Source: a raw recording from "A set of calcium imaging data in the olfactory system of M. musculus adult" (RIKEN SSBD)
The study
Two-photon GCaMP imaging in living adult mice of olfactory sensory neurons and of mitral/tufted cell dendrites in olfactory bulb glomeruli, under controlled nasal airflow and odor. Series vary airflow rate, odor, dilution, and periodic versus continuous airflow.

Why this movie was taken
It is one trial of many, here olfactory bulb mitral/tufted cells (dendrites in glomeruli, inferred) with valeraldehyde 1:100 and continuous airflow instead of sniff pulses. Odor, dilution and airflow are inferred from file labels; the meaning of "Bz" in the file name is not explained. The GCaMP variant is not recorded. Both panels show the same 509 x 24 µm strip. Top: gray fluorescence. Bottom: dF/F against the 47-52 s mean, blurred by 4 µm: black no change, red +30%, yellow +80%, white +150% or more, blue -25%, cyan -50%. There are 207 frames, 0.106 s apart, each the mean of 3 scans, from 47.0 to 68.8 s of a 76 s recording. Stimulus times are not recorded; onset near 54 s is inferred from other trials, and the odor may be pulsed. Motion and bleaching are uncorrected, detector offset is not subtracted, and the fixed scale can clip.

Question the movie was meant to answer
Does fluorescence along the strip change around odor presentation under continuous airflow, and if so where, when and in which direction?

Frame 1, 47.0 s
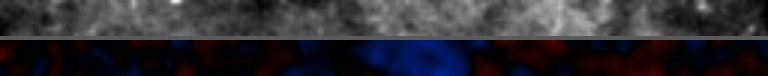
Mitral and tufted cells, the output neurons of the olfactory bulb, each send an apical dendrite into a glomerulus. There, axons from sensory neurons sharing one odorant receptor excite the tufts with glutamate, while periglomerular and short-axon cells shape that drive. GCaMP reports calcium entering the tufts during synaptic input and spiking. The resting fluorescence here is patchy, with brighter neuropil stretches separated by dimmer ones, probably several neighbouring glomeruli cut by the narrow strip.

Sniffing normally delivers odor in pulses, and airflow alone can drive sensory neurons: in other work, patterned or unpatterned airflow activated their axons in about half of glomeruli [PMC13116878]. Continuous flow removes the sniff rhythm, so this trial asks which glomeruli valeraldehyde excites or suppresses, and whether the response lasts or adapts.

Odor is probably still seconds away, yet the glomeruli are not equally quiet. One domain near the middle, roughly 70 µm across and so about glomerulus-sized, sits about 8% below its own 47–52 s mean, and up to 14% below in places, while its neighbours stay within weak, mottled deviations. Because the dip is confined to one domain, whole-field motion or bleaching explains it poorly. Its tufts are probably in a trough of spontaneous, shared activity and should be brighter later in the baseline; this is not evidence of odor-evoked inhibition.

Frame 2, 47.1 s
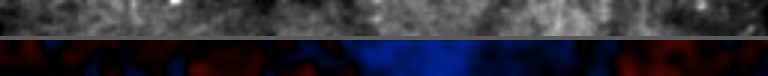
The tufts in the central domain remain in their low-calcium state, now about 11% below their mean, with the dip filling the same glomerulus-sized stretch and reaching its edges more evenly. Finding it again in a second, separately averaged frame makes photon noise an unlikely cause. Persistence over 0.1 s is also expected, because GCaMP usually takes one to several hundred milliseconds to follow a fall in calcium, so this says little yet about how long the tufts have been quiet.

The adjoining domain, bright at rest, goes from slightly above to slightly below its mean, while the tissue beyond it stays weakly positive. That shift of a few percent is close to frame-to-frame flicker, so a small tissue movement could explain it as well as a shared lull in input, and I would not read it as inhibition spreading between glomeruli.

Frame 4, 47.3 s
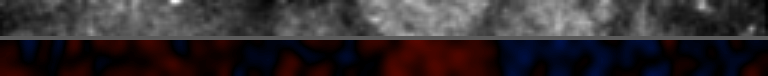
The tufts of the central glomerulus leave their trough abruptly. They are still about 9% below their mean one frame before this one, then jump to about 7% above it within about 0.1 s, and the domain also brightens in the raw fluorescence. The rise fills nearly the whole domain at once while the bright neighbouring domain stays slightly below its mean. Bright spots in and around the strip hold their places, so tissue movement explains this poorly.

A step this fast and this confined suggests that many tufts sharing one glomerulus received a common excitatory drive and let calcium in together. In other work, external tufted cells burst spontaneously, and glutamate and gap junctions synchronize the mitral and tufted cells of a glomerulus. That, or airflow- or breathing-driven sensory input, is a probable source; odor is not expected yet.

This bears out the earlier reading of a spontaneous trough, and shows that baseline swings can be abrupt.

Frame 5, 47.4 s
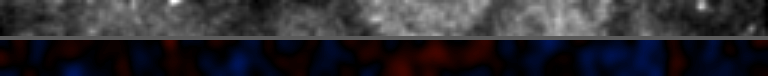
The central glomerulus's tufts stay above their mean, but the rise is already weaker and patchier, with gaps opening where the domain was almost evenly raised a frame ago. About half of it, from 7% down to 3% above the mean, goes in 0.1 s. That pace need not rule out calcium: fast GCaMP variants lose half their signal in roughly 0.14–0.28 s [PMC10060165], and the tufts are falling from their peak toward the trough level of a few frames ago, not toward the mean. A small, brief shared calcium transient therefore remains the likeliest reading, with noise contributing to the patchiness and a slight focus change not excluded.

The far flank of the bright neighbouring domain and the dimmer tissue beside it drop slightly further below their means, while the weakly positive tissue on the opposite side becomes mixed. These changes are close to flicker and follow no glomerular outline, so they do not show lateral inhibition. The baseline is simply unsettled, and an odor response must be larger or more sustained than this.

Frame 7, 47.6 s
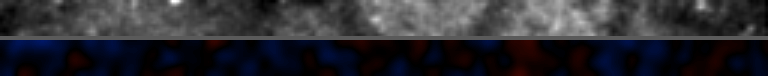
The central glomerulus's tufts do not sustain their rise. They slip about 2% below their mean one frame later and now sit at it, with only weak, mixed deviations. A fall of some 9% over 0.2 s is brisk, but calcium clearing toward the earlier trough level, 12% below the mean, could produce it with a fast GCaMP. A brief common drive to these tufts therefore stays possible; a small change of focus remains the alternative.

The dimmer tissue beside the central glomerulus and the far end of the strip were also 3–4% low in that intermediate frame, while most other stretches stayed near their means. Changes this small and brief resemble frame noise or a slight optical effect more than glomerulus-specific inhibition. The near part of the bright neighbouring glomerulus is now slightly above its mean, but no more than ordinary flicker.

The outer glomerular tissue at one end stays weakly low over two frames, too faint and brief to call suppression. No glomerulus shows a lasting response yet.

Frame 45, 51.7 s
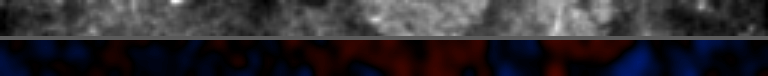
The central glomerulus's tufts still fluctuate around baseline rather than holding an odor response, and their swings look like shared activity. They sink again to 11–13% below their mean for about 0.3 s near 49.8 s, inside the same outline as the opening trough and with little change in the neighbouring glomeruli. About 0.5 s before this frame, the whole glomerulus rises 8–9% above its mean and brightens in raw fluorescence. It holds for two frames up to its own border, then returns near its mean within 0.1 s. The bright neighbouring glomerulus stays near or slightly below its mean.

Repeated rises and troughs within one outline argue against noise, and the landmarks move sideways by only a fraction of a micron. External tufted-cell bursts or breathing-linked sensory drive are probable sources. A pulsing focus shift remains possible, though it would have to affect one glomerulus far more than its neighbours.

A thin process beyond the bright glomerulus also flares by about 20% near 50.8 s for some 0.3 s, independently of the central tufts, and is slightly low now.

The central tufts are weakly raised again, but the signal spills into dimmer tissue beside them and the neighbouring glomerulus is mixed, so I would not count this as another transient.

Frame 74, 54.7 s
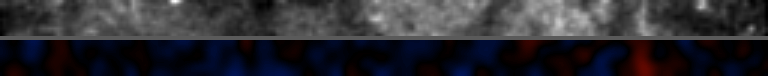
None of the glomeruli shows a sustained valeraldehyde response yet, although the inferred odor onset, near 54 s, has passed. The central glomerulus's tufts sink about 8–9% below their mean for two frames about 0.2–0.3 s before this one, then return to only slightly below it. The dip follows the glomerulus's outline, but it is no deeper than the trough at 47 s or another of 10–12% near 52.3 s, so its timing alone does not make it odor-evoked inhibition. A brief lull in shared input or a small focus shift is more likely.

The thin process beyond the bright neighbouring glomerulus is about 8% above its mean, having been raised, faded and returned within half a second. It brightens and dims without moving sideways by more than about half a micron, so lateral displacement explains it poorly; calcium in a dendrite, or the process passing slightly through focus, could each do so.

Odor delivery delay, receptor transduction or GCaMP's rise could still postpone a response, so the absence of one now does not show these glomeruli are insensitive.

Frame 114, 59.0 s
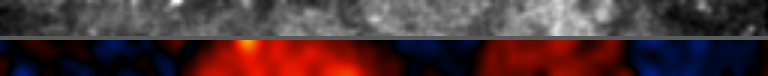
The glomeruli now answer the odor, each in its own way. At 55.1 s the tufts in a dimmer stretch, about 105 µm wide and bordering the central glomerulus opposite the bright one, jump from baseline to about +60–70% on average within 0.1 s, and locally past +100%. They have since fired seven calcium transients about 0.6 s apart, falling to near baseline between most of them; the latest peaked near 58.8 s and has decayed to about +25%. Its two lobes rise and fall in lockstep, so they are either one divided glomerulus or two sharing the same drive.

The outer glomerulus beyond that stretch fires only once. Starting 0.1 s later, it reaches about +110% at 55.4 s, the largest rise so far, then is back near baseline by 55.8 s without another strong transient. Rapid adaptation, feedback inhibition or a response to the odor front could each make it so brief.

The bright glomerulus rises from 55.3 s and stays 10–24% up, with a small ripple that is lowest when its pulsing neighbour peaks. Landmarks hold still, so movement does not explain these responses. Valeraldehyde-driven sensory input is probable given the timing; breathing, pulsed odor or external tufted-cell bursting could supply a rhythm that was absent from the baseline.

The central glomerulus is not excited. It drops 14% as the outer glomerulus fires, then ripples with small dips just after its neighbour's peaks. Inhibition by periglomerular or short-axon cells could do this, but its baseline troughs were nearly as deep and dim tissue far along the strip shows similar ripples.

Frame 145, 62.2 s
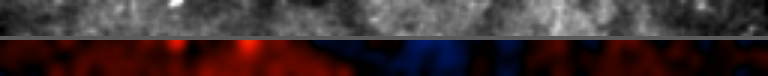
The valeraldehyde-timed response has ended, and it ended abruptly. The tufts of the two-lobed stretch beside the central glomerulus fire three more full-sized transients, at 59.4, 60.0 and 60.6 s, each averaging about +60%, and then stop. Because these peaks did not shrink, odor ending or a sudden inhibition is likelier than gradual receptor adaptation; without stimulus times I cannot separate the first two. Their calcium then undershoots from 61.1 to 61.7 s, averaging 10% below the mean at its lowest and about 20% below in the lobes, before climbing to about 9% above it by now. Local inhibition outlasting the excitation, or a brief loss of resting drive, could cause the undershoot.

The bright glomerulus has lost its steady elevation too, by about 61.6 s. The outer glomerulus steps up to about +10% within 0.3 s of the undershoot starting and stays there, too fast for slow focus drift. The central tufts jump briefly to +13% at 61.1 s and average about +6% during the undershoot. These opposite changes could reflect release from inhibition, but they are small and a quick focus change is not excluded.

One small spot at the edge of the two-lobed stretch, also its hottest point at 59.0 s, falls only to near baseline in the undershoot and has returned to about +25–30%. It is probably a cell body or process with its own time course.

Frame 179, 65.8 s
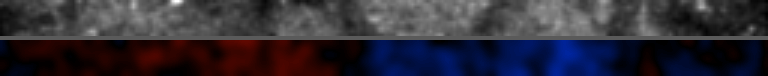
The glomeruli have not regained their valeraldehyde-timed response. The tufts of the two-lobed stretch climb to a smooth, low hump of about +12% near 62.5 s, without bursts, and have drifted down to about +5%; the outer glomerulus follows a similar slow decline to about +4%. A calcium rise after the undershoot could be rebound or an odor-off response. The small spot that was hot at 62.2 s has faded to about +10%, close to its surroundings, so its activity has probably ended too.

The bright glomerulus slides below its mean, averaging about 6% low since 63.5 s and 9% low now. This reverses its earlier elevation, as inhibition or reduced sensory drive after odor could do. The central glomerulus is 7% low now but has no steady suppression: it still swings, to +10% near 63.5 s and back to its mean about 0.4 s before this frame. Uniform bleaching would not spare the other half of the strip, but slow focus drift or tilt could produce part of this difference. The central tufts' last recovery came with no clear change in the two-lobed stretch, which weakens a reciprocal-inhibition reading.

The thin process beyond the bright glomerulus flares repeatedly and last fades unevenly from about +23% to near baseline over 0.6 s without shifting sideways. Calcium decay in a dendrite is possible, but so is the process moving through focus.

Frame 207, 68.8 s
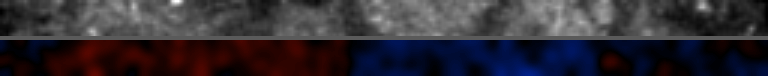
The glomeruli end the recording without regaining their valeraldehyde-timed response. The tufts of the two-lobed stretch now average only about 3% above their mean and the outer glomerulus about 6%, with no bursting, while the central and bright glomeruli average about 7% and 5% below theirs. A split lasting 3 s fits lingering calcium on one side and post-odor inhibition or reduced drive on the other, but it is also what slow focus drift or tilt would leave.

The central tufts keep swinging on top of this. They enter their longest trough here, 8–15% below the mean from 66.9 to 67.8 s, return near baseline by 68.0 s, dip to 12% low 0.2 s ago and have recovered by more than half within 0.1 s. The two-lobed stretch changes by only a few percent meanwhile and does not follow these swings, so they show neither reciprocal inhibition nor a drive shared with that glomerulus. Similar troughs before the odor suggest ongoing activity of the central glomerulus's own.

The clearest odor-timed changes in this trial therefore remain the ten transients of the two-lobed stretch from 55.1 s and the single large transient of the outer glomerulus at 55.4 s, with a smaller lasting rise in the bright glomerulus; suppression of the central and bright glomeruli is unproven.

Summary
Mitral and tufted cell tufts gather excitation from sensory axons inside glomeruli, where local interneurons shape it, and GCaMP reports the resulting calcium. From 47 to 54.7 s no glomerulus held a lasting response, although the central one swung between about 12% below and 9% above its mean. At 55.1 s the tufts of the two-lobed stretch jumped to about +60–70% on average, and locally past +100%. They fired ten calcium transients about 0.6 s apart, falling towards baseline between peaks and ending with a last peak at 60.6 s. The outer glomerulus beyond them fired once, reaching about +110% at 55.4 s and returning near baseline by 55.8 s. The bright glomerulus rose by about 10–24% from 55.3 s until just after 61 s. The two-lobed peaks were as large at the end as in the middle of the train, so receptor adaptation is an unlikely cause of the ending. Calcium there then dipped about 10% below baseline (61.1–61.7 s), rose more slowly to about +12% and faded after about 63 s. At 68.8 s only a few percent of elevation remained there, while the central and bright glomeruli were slightly low. Valeraldehyde-driven sensory input is the probable cause of the transients.

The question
The movie largely answers this. Fluorescence changes strongly around the inferred odor time, and mostly upward: repeated transients across the whole two-lobed stretch from 55.1 to about 60.9 s, one large brief transient in the outer glomerulus at 55.2–55.7 s, and a modest sustained rise in the bright glomerulus. The central glomerulus was not excited. Its 14% dip at 55.4 s is hardly deeper than its troughs before odor, so suppression is unproven, as is the late 5–7% decline of the central and bright glomeruli, which focus drift could mimic. Sideways tissue movement stayed within a fraction of a micron and does not explain the main responses. Without stimulus times or a no-odor trial, odor causation is inferred, and one trial cannot isolate the effect of continuous airflow.

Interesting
1. The two-lobed tufts fire at about 1.7 Hz despite nominally continuous airflow, with no such rhythm before or after. The bright glomerulus carries a small ripple at the same rate, lowest when its neighbour peaks. Breathing, pulsed odor or external tufted-cell bursting could set the rhythm. The rhythm is certain; its source is unknown. Recording respiration, odor concentration and airflow together would test this, followed by glutamate-receptor block.

2. The outer glomerulus gives one large response at onset and then stays near baseline while its neighbour responds ten times. Fast adaptation of its receptor, strong feedback inhibition, or a response to the odor front or a pressure step could explain this. The event is certain, its cause a guess. Repeated trials with clean-air steps, longer odor and GABA-receptor block would separate these.

3. The two-lobed tufts undershoot for about 0.6 s after the last transient, then rise again for about 1.5–2 s, while the outer glomerulus steps up to about +10% and the central one is briefly raised. This could be inhibition from periglomerular or short-axon cells followed by rebound, or an odor-off response. I am moderately sure the sequence is physiological, because neighbouring glomeruli change in opposite directions within 0.3 s, though a focus change is possible. Repeated trials with varied odor duration and GABA-receptor block would test it.

